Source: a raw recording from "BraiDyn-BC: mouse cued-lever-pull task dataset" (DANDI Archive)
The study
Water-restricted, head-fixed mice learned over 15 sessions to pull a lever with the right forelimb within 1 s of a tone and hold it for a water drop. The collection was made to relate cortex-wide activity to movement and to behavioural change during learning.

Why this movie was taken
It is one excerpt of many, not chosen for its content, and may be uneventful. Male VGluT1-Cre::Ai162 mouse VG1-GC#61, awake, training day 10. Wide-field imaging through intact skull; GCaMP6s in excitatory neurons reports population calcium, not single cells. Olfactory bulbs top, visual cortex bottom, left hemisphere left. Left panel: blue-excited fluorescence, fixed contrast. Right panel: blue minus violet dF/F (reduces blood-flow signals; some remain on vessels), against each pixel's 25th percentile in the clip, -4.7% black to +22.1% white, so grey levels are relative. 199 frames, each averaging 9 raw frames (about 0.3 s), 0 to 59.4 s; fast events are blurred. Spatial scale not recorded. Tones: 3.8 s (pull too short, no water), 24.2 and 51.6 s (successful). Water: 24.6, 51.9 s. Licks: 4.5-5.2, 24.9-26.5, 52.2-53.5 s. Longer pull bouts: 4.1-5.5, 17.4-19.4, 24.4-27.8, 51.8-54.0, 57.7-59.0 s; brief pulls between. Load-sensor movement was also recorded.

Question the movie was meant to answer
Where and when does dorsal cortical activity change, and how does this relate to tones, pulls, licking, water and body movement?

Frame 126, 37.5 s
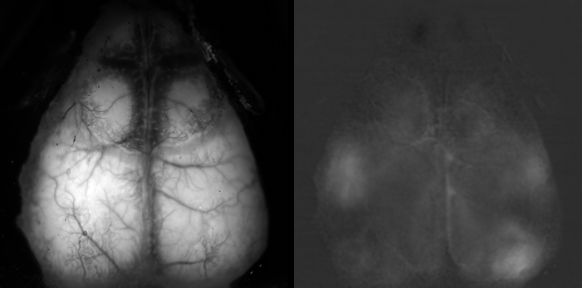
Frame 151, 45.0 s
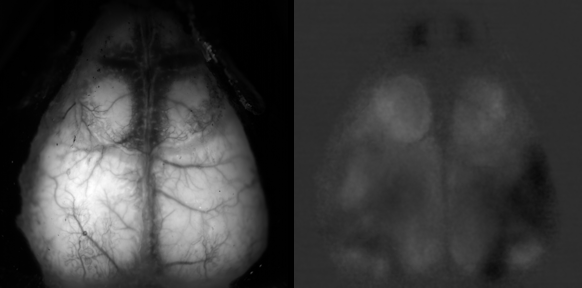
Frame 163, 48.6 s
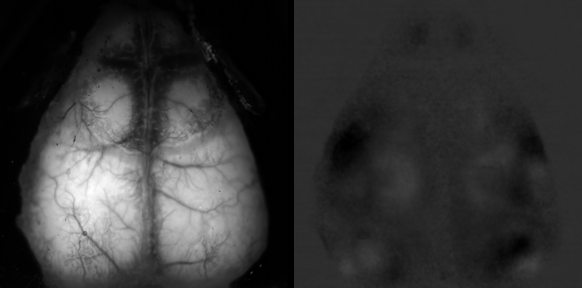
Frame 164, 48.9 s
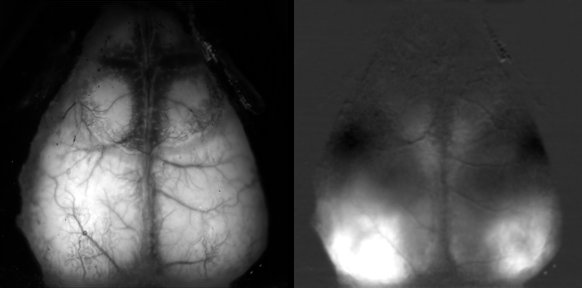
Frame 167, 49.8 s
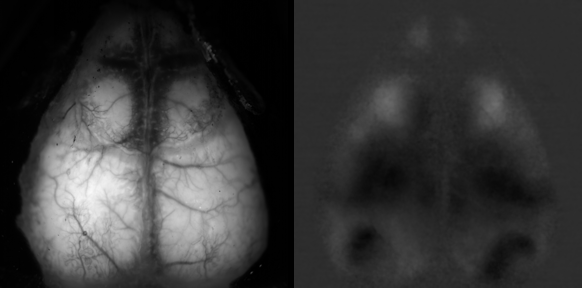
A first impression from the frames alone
Visual activity collapses from its centre, leaving a ring. Seen: at 39.0, 40.5 and 49.2 s the right visual focus has a darker core inside a brighter rim, and by 49.8 s the cores on both sides are below reference. The ring at 39.0 s precedes the 40.2 s burst, so it does not need a large burst. Inference: fast feedback inhibition or adaptation may be strongest where drive is strongest, perhaps V1 against the surrounding higher visual areas, or activity may spread outward as an annular wave. Early local blood absorption that the violet subtraction misses could also darken the core.

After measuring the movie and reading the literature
Visual rings: earlier right dip, faster left fade
The rings in this mouse's visual cortex are real, but in both of the large bursts checked the right-hand centre was already low beforehand, whereas on the left the centre faded faster than its surroundings.

The first reader saw rings in the visual cortex of a head-fixed mouse and read them as activity collapsing from its centre. The rings are there: a dark core enclosed by brighter cortex on the right at frames 131, 136 and 165, and on both sides at 165-167. They exceed noise and are present in blue fluorescence before violet subtraction. Changing the reference level leaves the rings around both bursts in place, but not securely the early one at frame 131, which subtraction also strengthens.

What could not be tested comes first: full-rate timing, the true violet channel, atlas position, eye movement and inhibitory cells were unavailable, so cause and mechanism are open.

The timing divides the hemispheres. On the right the dip precedes the burst in 2 of 2 cases. At 48.9 s core and rim then rise equally, by 15 to 16 %, and lose similar fractions, so the dip is simply carried through. At 40.2 s this is only partly so: the core rises less and falls further. In neither right burst is the centre faster than nearby displaced centres. The same patch was brighter than its surround earlier, so it is not a vessel. A local low patch with a broad burst added on top fits best.

On the left the reader's idea fares better. At 48.9 s, one frame after the peak, the core keeps 55 % of its rise and cortex 36-42 px away 75 %. All radii fall together, so the apparent expansion is uneven decay, not a moving crest. Both left bursts beat all displaced centres. Across 20 hemisphere-events from four movies and two mice, 14 beat at least six of eight, 6 did not, and many differences were tiny; at two frames the sign reversed in 3.

The pre-burst pattern was carried through clearly in 13 of 20 hemisphere-events, though neighbouring frames resemble each other anyway; one burst in another mouse failed on both sides.

Rings of 1 point or more occur in all five other movies, at scattered sites, and are much rarer than bright bumps, as expected of patchy ongoing activity.

The passages read of the source paper, a dataset descriptor, report no such ring; recording was in darkness. The nearest paper opened, PMC6510533, already shows local ongoing activity adding to visual responses, and PMC11002944 shows depression after activation. What is left is the ring shape within a visual area and a weak centre-first decay.

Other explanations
Residual blood absorption at the core, about 10 %. For: the true violet channel was unavailable and subtraction strengthens frame 131. Against: ring in blue alone, small estimated violet index, left ring forms within 0.3 s.
Expanding annular wave, about 5 %. For: the left profile maximum moves outward. Against: all radii fall together. Waves faster than 0.3 s a frame are untestable here.
Inhibition scaled to drive: about 20 % as a contributor on the left, under 10 % on the right; mechanism untested. For: rho of local amplitude with fraction left at two frames is negative in 16 of 20, -0.39 at left 164. Against: positive in 4 of 20; amplitude is also the denominator, which biases rho; right at 135 the smaller-rising core drops as far (14.8 against 15.2).
V1 against higher visual areas, about 10 %. For: V1-shaped dark patches at 168. Against: cores at 165-167 lie inside those patches (by eye, no atlas).
Reference choice or clip excerpt, about 5 % for the main rings, substantial for frame 131. Against: sign is kept under six references at 134-136 and 163-167 on the right. For: magnitude varies about two-fold and frame 131 changes sign.
Averaging 9 raw frames: it could blur centre and rim onset differences, so the equal rise at 164 and the order of events within 0.3 s are not resolved; it cannot make a spatial ring from a uniform signal.
Vessel, clipping or motion, under 3 %: site changes sign over time, blue unsaturated, shift at most 0.18 px.

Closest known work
PMC6510533 (opened, passages), nearest. Same: wide-field mouse visual cortex, ongoing activity local to areas and adding to evoked responses. Differs: area-level and visually driven; no ring within V1.
PMC11002944 (opened, passages). Same: wide-field excitatory GCaMP6s in mouse visual cortex, activation then depression around the site. Differs: 10 s of microstimulation or visual stimulation.
PMC5550430 (opened, passages). Same: V1 events as standing waves, later seizure overestimated at the focus and underestimated around it. Differs: drug-induced epileptiform activity.
PMC10506534 (opened, passages). Saccade-responsive visual neurons, a possible source of bursts; single cells.
PMC9534749 (abstract only). Saccade-related non-visual input to V1.
Left as new: only the sub-area ring shape in spontaneous bursts in the dark, and a weak centre-first decay.

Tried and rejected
Collapse from the centre as the cause of the right ring: rejected for frame 164, not fully for 135. Violet-subtraction origin: rejected except as strengthening frame 131. Reference choice: does not remove the main rings, does undermine frame 131. Clipping and motion. Fixed pattern. Ring as a rare class: rings occur in every movie and bumps are commoner. Undershoot scaling with local peak: not supported on the right at 135. First report's 20 of 20 lacked a displaced-centre control; with it the count is 14 of 20. Bursts were chosen from the largest rises and by eye, and two other mice (other3, other5) had no clear visual burst to test. Literature searches found no such ring; title and abstract search is limited.

